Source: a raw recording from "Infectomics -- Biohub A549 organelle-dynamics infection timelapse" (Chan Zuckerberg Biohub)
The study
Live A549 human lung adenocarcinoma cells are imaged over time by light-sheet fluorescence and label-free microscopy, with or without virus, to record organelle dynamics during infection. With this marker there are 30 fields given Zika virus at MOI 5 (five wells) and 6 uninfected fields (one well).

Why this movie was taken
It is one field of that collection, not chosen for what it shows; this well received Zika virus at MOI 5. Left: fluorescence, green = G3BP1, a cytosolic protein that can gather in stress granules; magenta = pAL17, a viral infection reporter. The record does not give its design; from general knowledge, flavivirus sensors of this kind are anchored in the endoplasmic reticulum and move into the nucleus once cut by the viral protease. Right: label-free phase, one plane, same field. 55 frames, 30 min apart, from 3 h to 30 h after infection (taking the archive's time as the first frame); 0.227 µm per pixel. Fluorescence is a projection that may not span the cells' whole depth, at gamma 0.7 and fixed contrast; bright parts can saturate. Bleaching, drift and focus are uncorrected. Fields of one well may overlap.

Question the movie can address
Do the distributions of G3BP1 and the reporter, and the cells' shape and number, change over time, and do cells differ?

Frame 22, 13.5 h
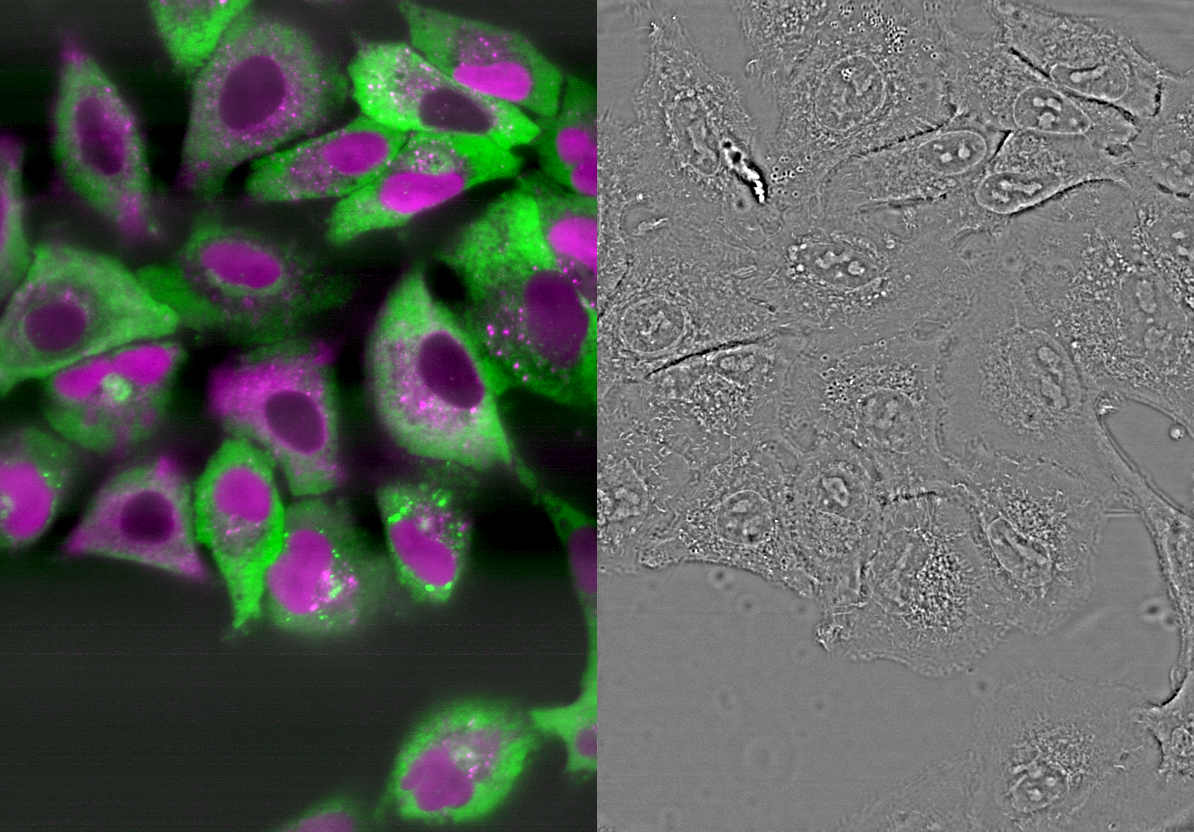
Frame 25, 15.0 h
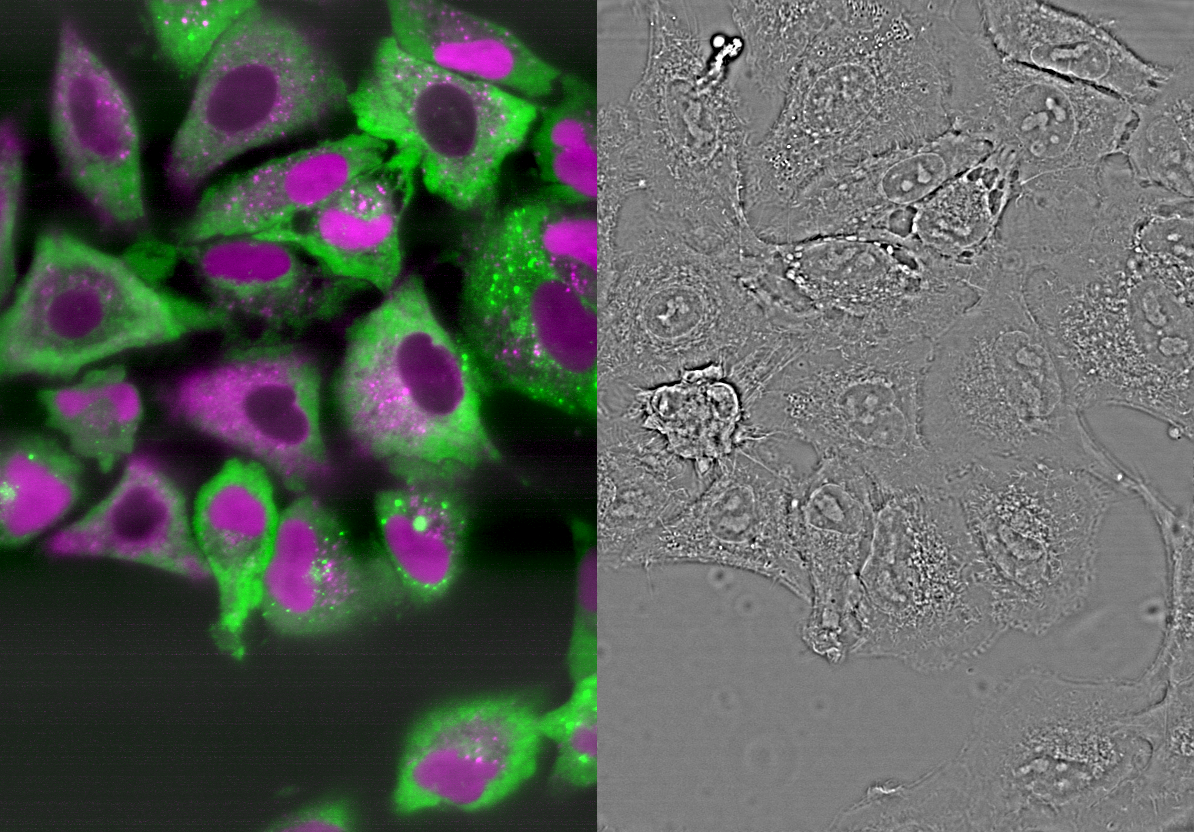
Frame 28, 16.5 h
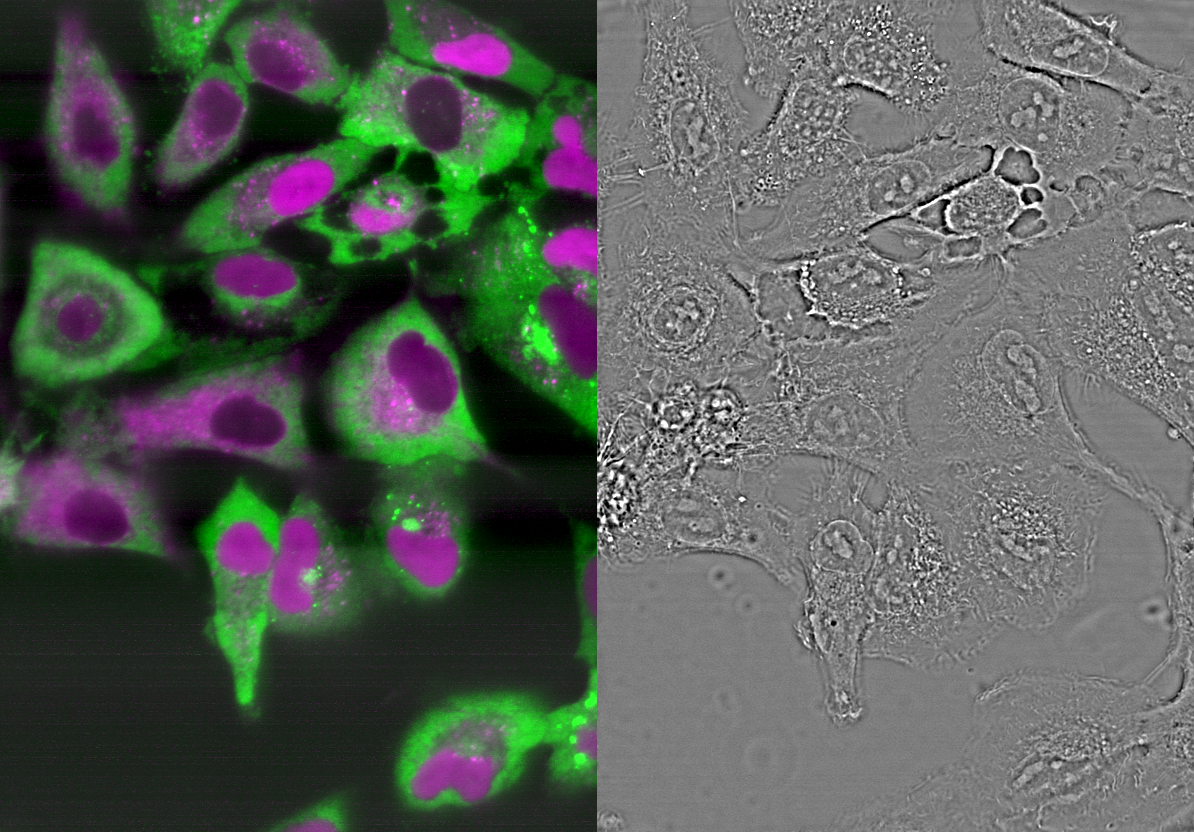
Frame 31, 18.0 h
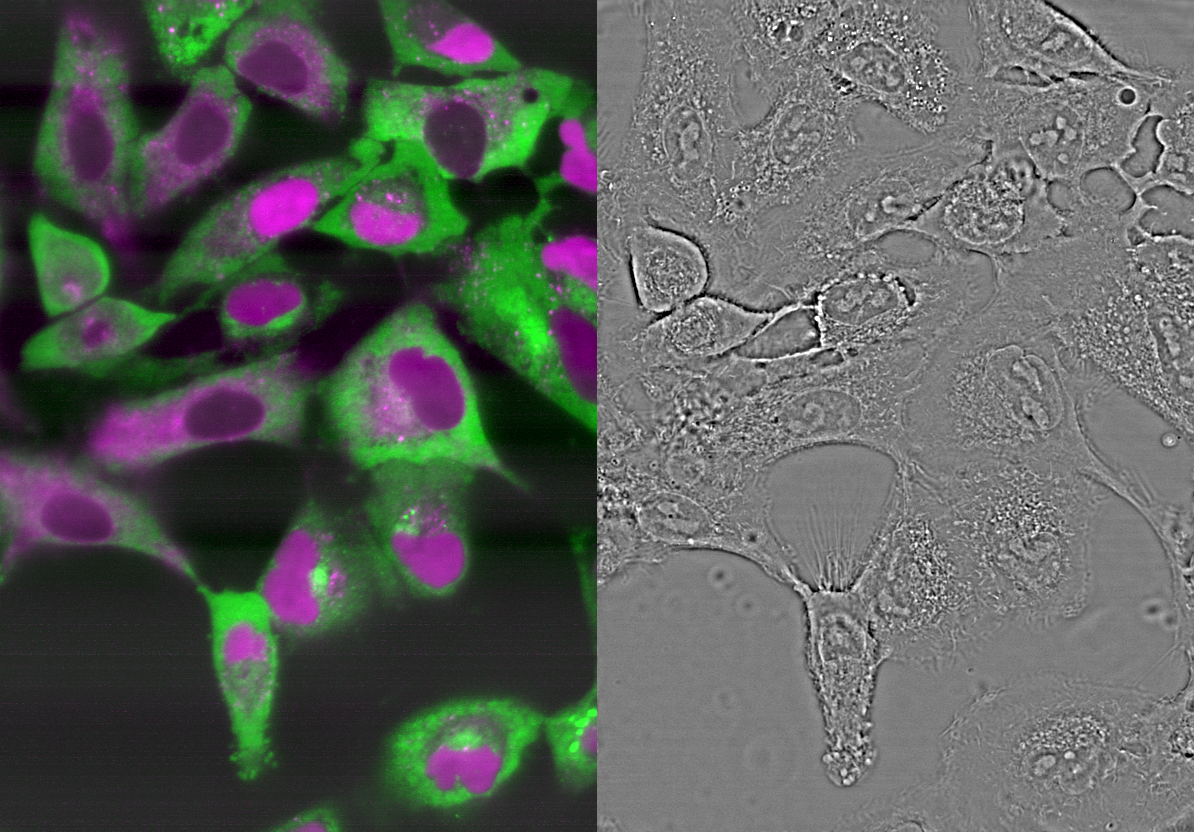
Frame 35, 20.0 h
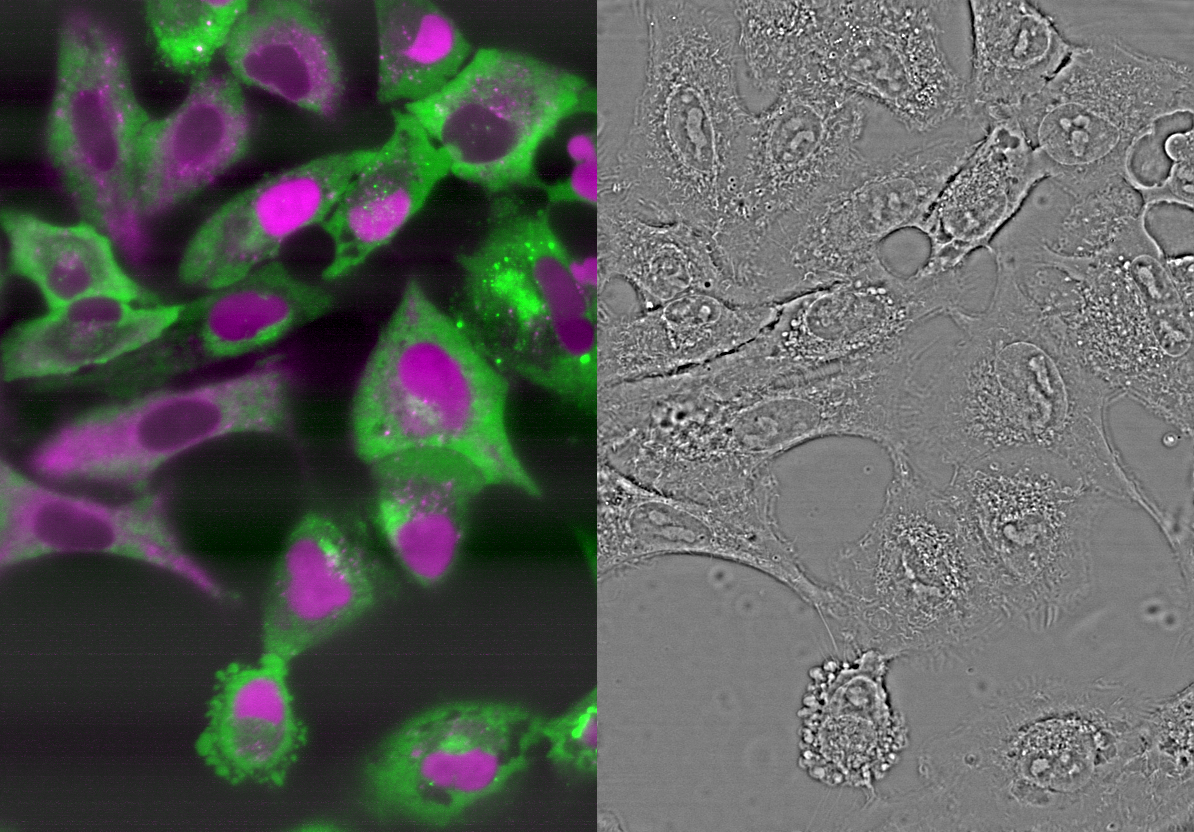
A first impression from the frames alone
Scattered G3BP1 dots gather into one or a few large bodies by the nucleus before the cell either clears them or collapses. Seen: the second granule-bearing cell goes from peripheral dots at 13 h to one large juxtanuclear body by 15 h. The first cell has a large bright patch in its nuclear cleft at 17.5 h, and the right-edge cell's dots become clusters by 16 to 16.5 h. All three then lose most of their condensed G3BP1 (right-edge cell by 18 h, sisters by about 20.5 h) and later form small dots again. The left-side cell's central body brightens through 14.5 h, and the cell collapses by 15 h. Known: stress granules can fuse and move along microtubules. Inference: coalescence may be a distinct stage before clearance, such as disassembly, autophagy or viral remodelling, so dots might nucleate afresh in each cycle. The notes describe merging and cycling but not this order across cells.

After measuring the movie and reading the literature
Nuclear-side G3BP1 mass need not be merged dots
In seven Zika-infected lung cells followed closely, the stress-granule protein G3BP1 formed one large mass beside the nucleus; in five the site was faintly or clearly bright before obvious dots, so merging of dots followed by clearance is not the general sequence, though half-hour frames cannot rule out some merging.

What could not be tested comes first. There is no marker for the nature of the body, frames are 30 min apart so fusion cannot be followed, the projection may hide depth, and two automatic detectors failed on uninfected fields, so nothing here is a prevalence. Cells were picked by eye: four named and three in other wells, plus one dot-only cell.

The bodies are real. All four named cells develop a G3BP1 mass in or beside the nuclear dent, and one cell in each of three other infected wells does too. None was recognised in sampled frames of two uninfected fields from one well, although small specks and one speckled edge cell occur there.

The claimed order does not hold generally. Against 2,700 random cytoplasmic positions in uninfected cells, the B6 cell's site rises from 1.3 to 3.6 times its surroundings with no bright dots, and a D5 cell reaches 2.0-2.6 times with none or one. A C5 cell is similar but less clean. In the left and right-edge named cells a faint patch precedes the dots, only weakly, and the main brightening comes with or after them. In the two sisters the dots come first or together, and the second sister looks like the first reader's description: dots fall from 14 to 6 as the body grows. So the patch comes first in five of seven cells and does not in two. Conversely, one D5 cell keeps scattered dots from 13.5 to 30 h without a body or clearance.

Clearance is mixed. The right-edge mass loses its compactness but not its total signal by 18 h; the second sister's body dims at 17.5-18 h and is bright again at 19 h with one dot left. The left cell does collapse.

The best reading is two partly separable G3BP1 pools, dots and a juxtanuclear site that loads in place, with some merging possible in some cells. Earlier reporter signal at the site and nuclear reporter in these cells suggest a replication compartment; a centrosomal deposit is not excluded. Projection or thick cytoplasm could produce the faint early patches and the diffuse late one, but hardly the sharp bodies.

The record reports none of this. Nearest is PMC6613768, which shows G3BP1 at Zika replication sites in fixed cells; PMC10754076 shows the compartment forming live without G3BP1. What remains new is the live, per-cell separation of body and dots, in few cells.

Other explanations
1. Coalescence then clearance. For: 2 of 4 named cells have dots first or together; dots decline as the body grows in the second sister and right-edge cell; the left body jumps when dots appear. Against: B6 and D5 bodies with no or almost no dots, a dot-bearing cell with no body, second sister's body re-forming with 1 dot. As the general route 0.15; as a contributor in some cells perhaps 0.4.
2. Aggresome/centrosomal or autophagic deposit. For: nuclear dent, compact, persistent. Against: dims and returns within 1-1.5 h, mesh-like. About 0.25; untested.
3. Thick cytoplasm in the projection. For: diffuse late right-edge patch, weak pre-dot patches (92nd-98th percentile). Against: sharp bodies above the 99th percentile of the uninfected null, reporter not equally raised. About 0.1 for compact bodies, higher for the faint early patches.
4. Bleaching, contrast, focus. No step in mean green makes bodies; about 0.03 for the bodies, but single-frame dips such as 13.5 h could be focus.
5. Tagged-G3BP1 condensation unrelated to virus. No such body recognised in 2 uninfected fields, but small specks occur in several cells and a speckled bright cell sits at the right edge of D6_0002 from about 18.5 h, so dots are not strictly absent. About 0.05 for the bodies.

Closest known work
Nearest: PMC6613768 (opened). Zika, fixed Huh7, MOI 5, one day: G3BP1 strongly colocalises with dsRNA, partly with NS5, and co-purifies with replication complexes; about 10% of infected cells have granule foci (TIA-1). Same: G3BP1 moved to replication sites plus occasional granules. Differs: fixed, no order in time. Left as new: live, per-cell evidence that body and dots can occur apart.
PMC10754076 (opened). Live super-resolution of ER in Zika-infected cells: replication compartments grow, merge and converge into perinuclear main compartments (50-300 µm2, rising from 16 hpi). Same: perinuclear compartment built over hours. Differs: ER label, no G3BP1 in passages read; precursors do merge; compartments larger and later than the compact bodies here.
PMC10830107 (opened). G3BP1 condenses untranslating Zika/West Nile RNA; correlates with disrupted replication organelles. Differs: no such sequence in passages read.
PMC12282152 (abstract only): arterivirus recruits G3BP1 to replication sites without granules.
PMC8857493 (abstract only): flavivirus uses VCP-NPL4 for granule disassembly.

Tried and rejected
Two whole-field body detectors failed: they fired as often on bright cell edges in uninfected fields (232 and 176, against 221-395 infected). The low-threshold dot count picks up texture (20-27 in the left cell before any dots are visible), so the bright-dot count of a check is used. Cytoplasm-normalised peaks of a check are inflated where the ring includes background (second sister 3.4 and 5.0 at 12 and 12.5 h, no body visible; left cell before dots), so order rests on the local-ring measure of a check. That measure under-reads bodies wider than the ring (right-edge cell). Its uninfected null used random positions, not juxtanuclear ones, and my cells were chosen by eye, so percentiles are descriptive. Largest-component size in the D5 dot cell was contaminated by neighbours, already 7-10 µm2 before its dots, so absence of a body there is by eye. Mass balance not attempted because of saturation.

